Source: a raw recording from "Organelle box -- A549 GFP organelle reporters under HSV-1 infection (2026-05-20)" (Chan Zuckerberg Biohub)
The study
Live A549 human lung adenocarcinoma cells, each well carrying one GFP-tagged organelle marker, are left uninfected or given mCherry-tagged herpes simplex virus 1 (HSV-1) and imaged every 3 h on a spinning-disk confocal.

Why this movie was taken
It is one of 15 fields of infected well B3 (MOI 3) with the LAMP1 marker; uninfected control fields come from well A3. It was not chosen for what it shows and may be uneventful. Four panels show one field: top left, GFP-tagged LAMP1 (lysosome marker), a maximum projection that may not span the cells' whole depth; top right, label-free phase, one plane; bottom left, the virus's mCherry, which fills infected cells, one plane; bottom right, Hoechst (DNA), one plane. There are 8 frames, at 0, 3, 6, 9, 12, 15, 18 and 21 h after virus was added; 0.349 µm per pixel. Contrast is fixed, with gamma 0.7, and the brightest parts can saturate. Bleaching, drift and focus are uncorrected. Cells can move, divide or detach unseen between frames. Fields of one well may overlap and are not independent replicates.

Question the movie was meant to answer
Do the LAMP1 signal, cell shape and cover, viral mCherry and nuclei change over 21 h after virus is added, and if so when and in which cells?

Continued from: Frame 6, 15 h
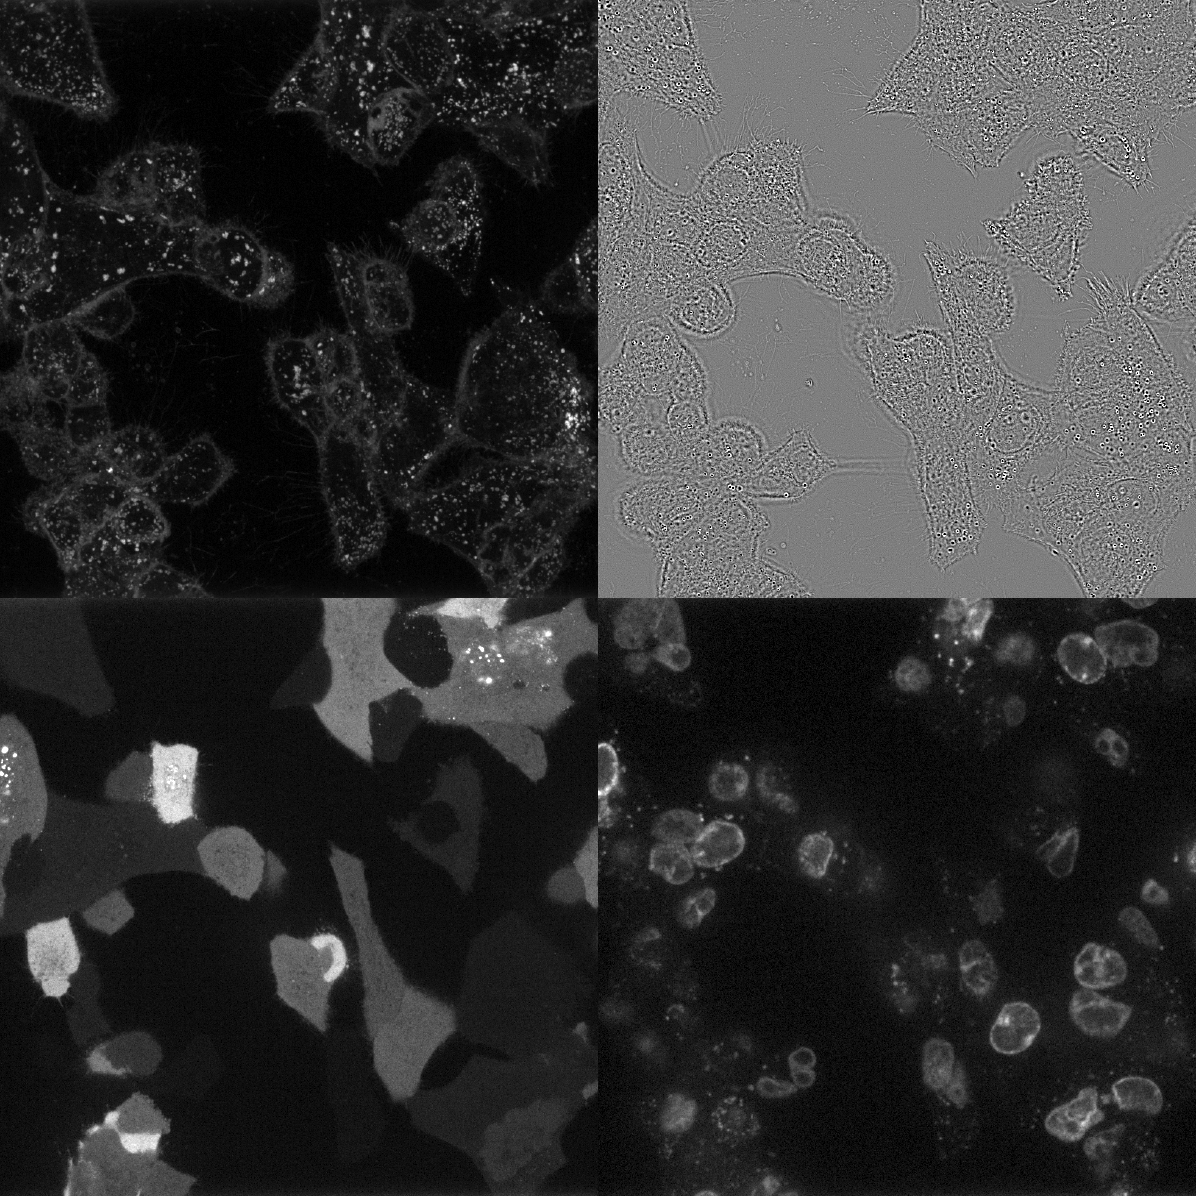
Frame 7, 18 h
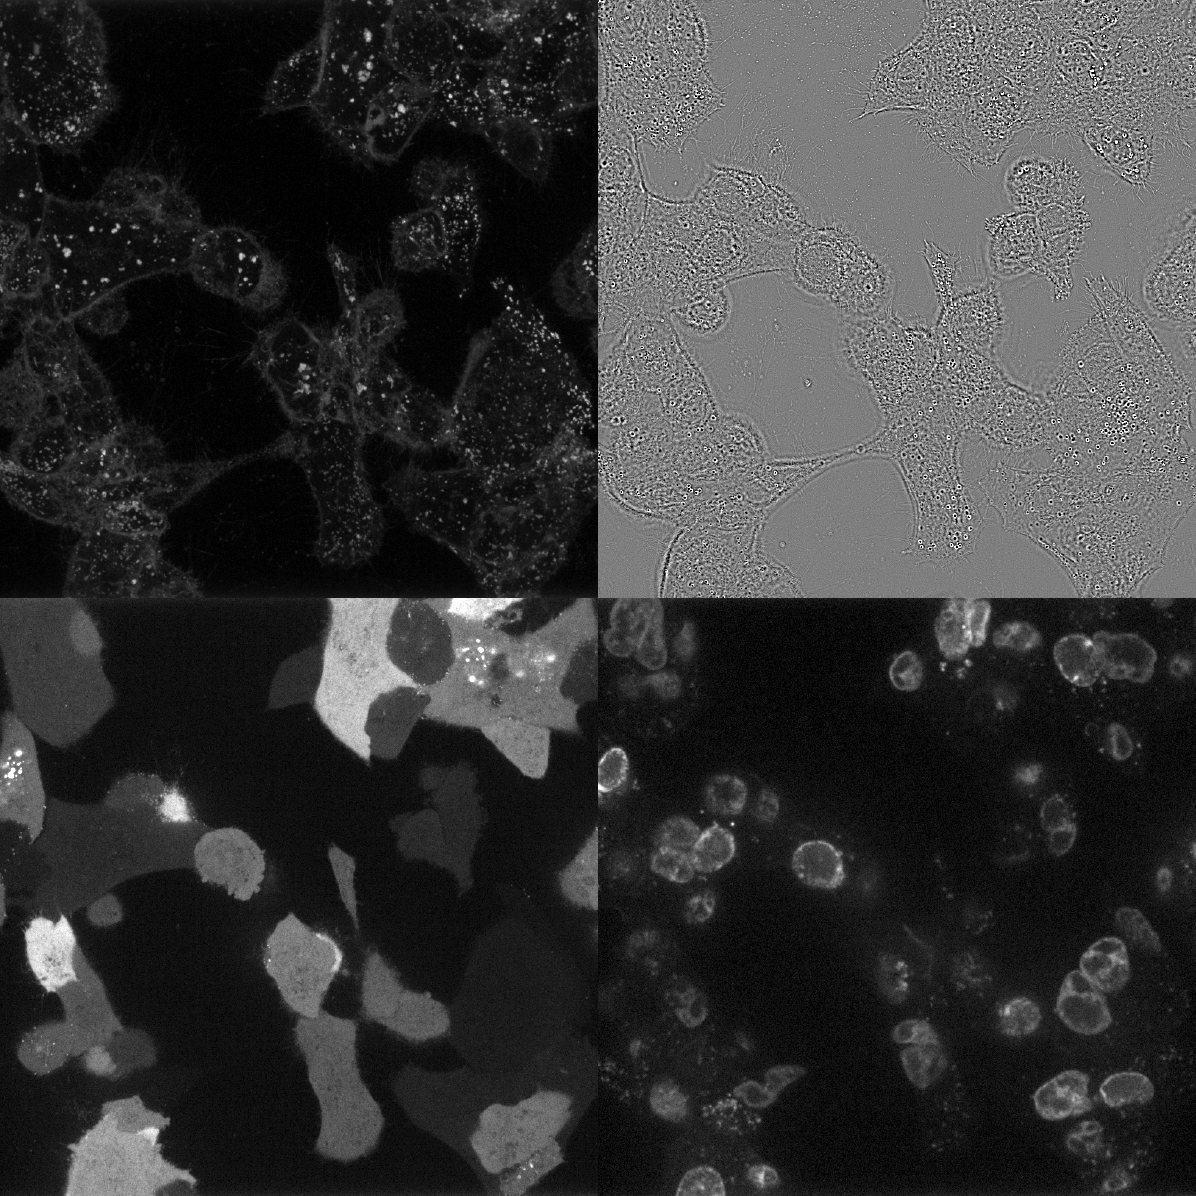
Viral expression now reaches several cells that were dark or nearly so at 15 h. The column-shaped cell below the centre becomes clearly mCherry-positive, as do a rounded cell among the bright upper-right cells, one of the isolated pair, and cells in the lower-left and lower-right groups. The column cell contracted before its reporter rose, so cytopathic change can probably precede visible mCherry; pulling by neighbours remains possible. Total bare area barely grows over this interval, so individual cells now change shape more than the sheet as a whole withdraws.

Some strongly expressing cells are collapsing. The bright rectangular cell shrinks to a small spiky patch among retraction fibres, probably because it has rounded out of the single plane or partly detached. The central crescent thins, and the elongated cell's mCherry separates into a sliver and a compact body, although a thin or overlapped bridge could be missed.

Chromatin forms a clear rim in the rounded left-group tip cell. The bright upper cell's LAMP1 gathers into fewer, coarser bodies than at 15 h. The large, faintly positive right-hand cell keeps fine puncta, so lysosomal remodelling remains selective.

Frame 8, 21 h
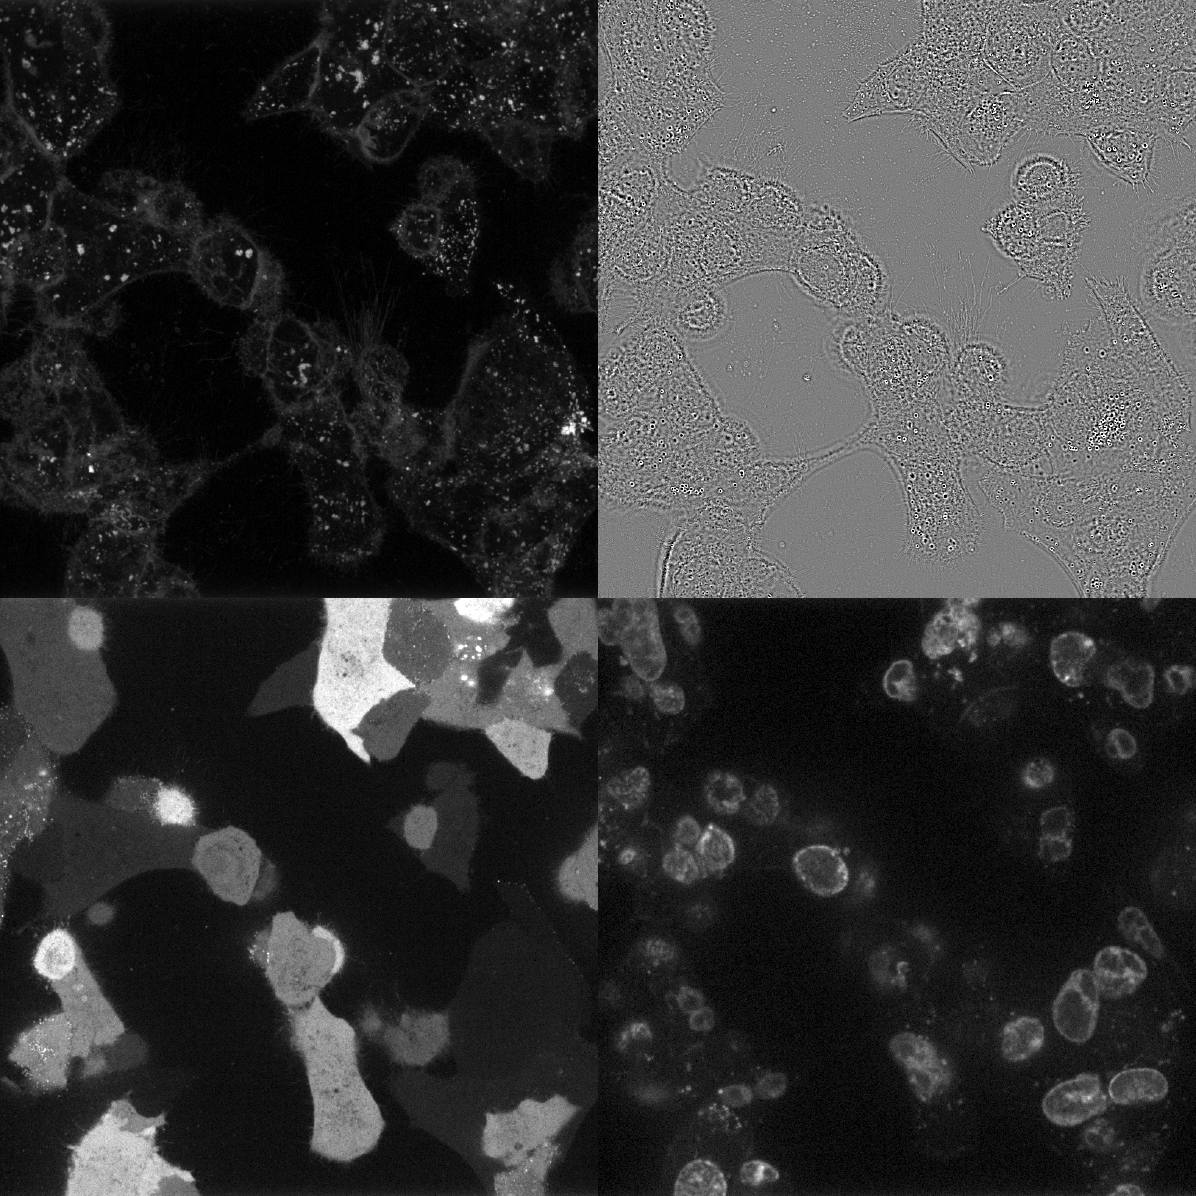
Viral expression keeps rising while several infected cells round up, probably as adhesion and cytoskeletal tension fail. The column-shaped cell, already positive at 18 h, roughly doubles its mCherry. The angular bright cell near the left edge becomes a rounded body with a dimmer centre, and one of the isolated pair contracts into a brighter oval. Rounding thickens the cytoplasm in the single plane, so part of that brightening may be geometric.

The elongated central cell's thin sliver withdraws or detaches, leaving a fan of LAMP1-positive retraction fibres. The left-edge cell's large mCherry foci give way to finer, scattered specks, through dispersal or a change in the plane sampled; similar fine specks show in cells of the lower-left and lower-right groups.

Lysosomes still respond selectively. A positive central cell keeps a curved LAMP1 clump, perhaps fused or closely packed lysosomes, and the bright upper cell's LAMP1 bodies are now very coarse. A bright cluster beside the large, barely positive right-hand cell is not new: it was present at 12 and 15 h, loosened at 18 h and is compact again. Chromatin rims persist in the left-group tip cell and the lower-right pair. Two uninfected fields stay closed or nearly so, with textured nuclei and mostly fine puncta, so retraction, margination and coarsening are probably linked to infection, though the mechanisms stay open.

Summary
HSV-1 delivers its genome to the nucleus, expresses its genes and replicates its DNA there, then uses host membrane traffic for assembly and egress. LAMP1-GFP marks the lysosomes and late endosomes of that traffic. At 0–3 h the A549 sheet is nearly confluent, with mostly dispersed LAMP1 puncta, textured chromatin and no mCherry-filled cell. By 6 h cells retract, opening gaps crossed by LAMP1-positive threads, while mCherry is barely detectable in one cell and perhaps a trace in another. About a dozen cells are clearly positive at 9 h and roughly twice as many at 12 h, and expression keeps rising and reaching new cells through 21 h. Chromatin rims appear at 9 h and are widespread by 12 h, consistent with replication compartments pushing host DNA outward. From 15 h, some infected cells replace fine puncta with fewer, larger LAMP1 bodies, while others keep theirs. Late on, several strongly expressing cells round up or shrink, yet many cells remain attached and spread at 21 h.

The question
The movie answers largely. All four readouts change. Bare substrate rises from none at 3 h to about 3% of the field at 6 h, 15% at 9 h, 26% at 12 h and 34% at 15 h, then nearly levels off at 36%. mCherry is barely detectable at 6 h, plain at 9 h, and bright but uneven through 21 h. Chromatin margination begins at 9 h and is clear at 12 h, including in strongly positive cells. LAMP1 changes least uniformly: larger bodies are seen from 15 h in the left-group tip cell, its large neighbour and some central and upper cells. A second infected field loses cover and gains coarse LAMP1 bodies similarly. Two uninfected fields do not: they start about 20% bare and close to about 2%, keep textured nuclei, and their LAMP1 puncta become finer and dimmer. Infection is therefore the likeliest cause, but the control is one well that began sparser, so density is not matched. Hoechst also fades in uninfected cells, though less, so its brightness alone is not a viral readout, and 3 h gaps prevent tracking every cell.

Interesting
1. Retraction precedes visible reporter. Gaps open by 6 h, and the column-shaped cell contracts by 15 h, before its mCherry rises. Early viral proteins or pulling by neighbours could be responsible; imaging stress is unlikely, because a confluent uninfected sheet stayed closed from 9 to 21 h. The order is fairly sure, the mechanism is not. Compare UV-inactivated virus and density-matched controls, and stain ICP4 at 6 h.

2. Some cells switch on mCherry only at 15–21 h. They may have received few genomes, been delayed by host restriction, or been infected by neighbours' progeny. Late onset is clear, spread is a guess. Neutralising antibody added after entry would reduce cell-free spread, though not direct cell-to-cell transfer.

3. Lysosomes enlarge or cluster in only some infected cells. Detected bodies larger than 4 µm² make up about 15–19% of LAMP1 objects at 15–21 h here, against about 5–9% in the uninfected fields, partly because control puncta dim. Fusion, blocked degradation or inward transport could do this. A link to infection is moderately sure, but dense-lysosome cells exist without virus, and one tight cluster, formed by 3–6 h, probably loosened as its cell became mCherry-positive. Score LAMP1 body size against mCherry onset across A3 and B3, with acidity and cathepsin probes.

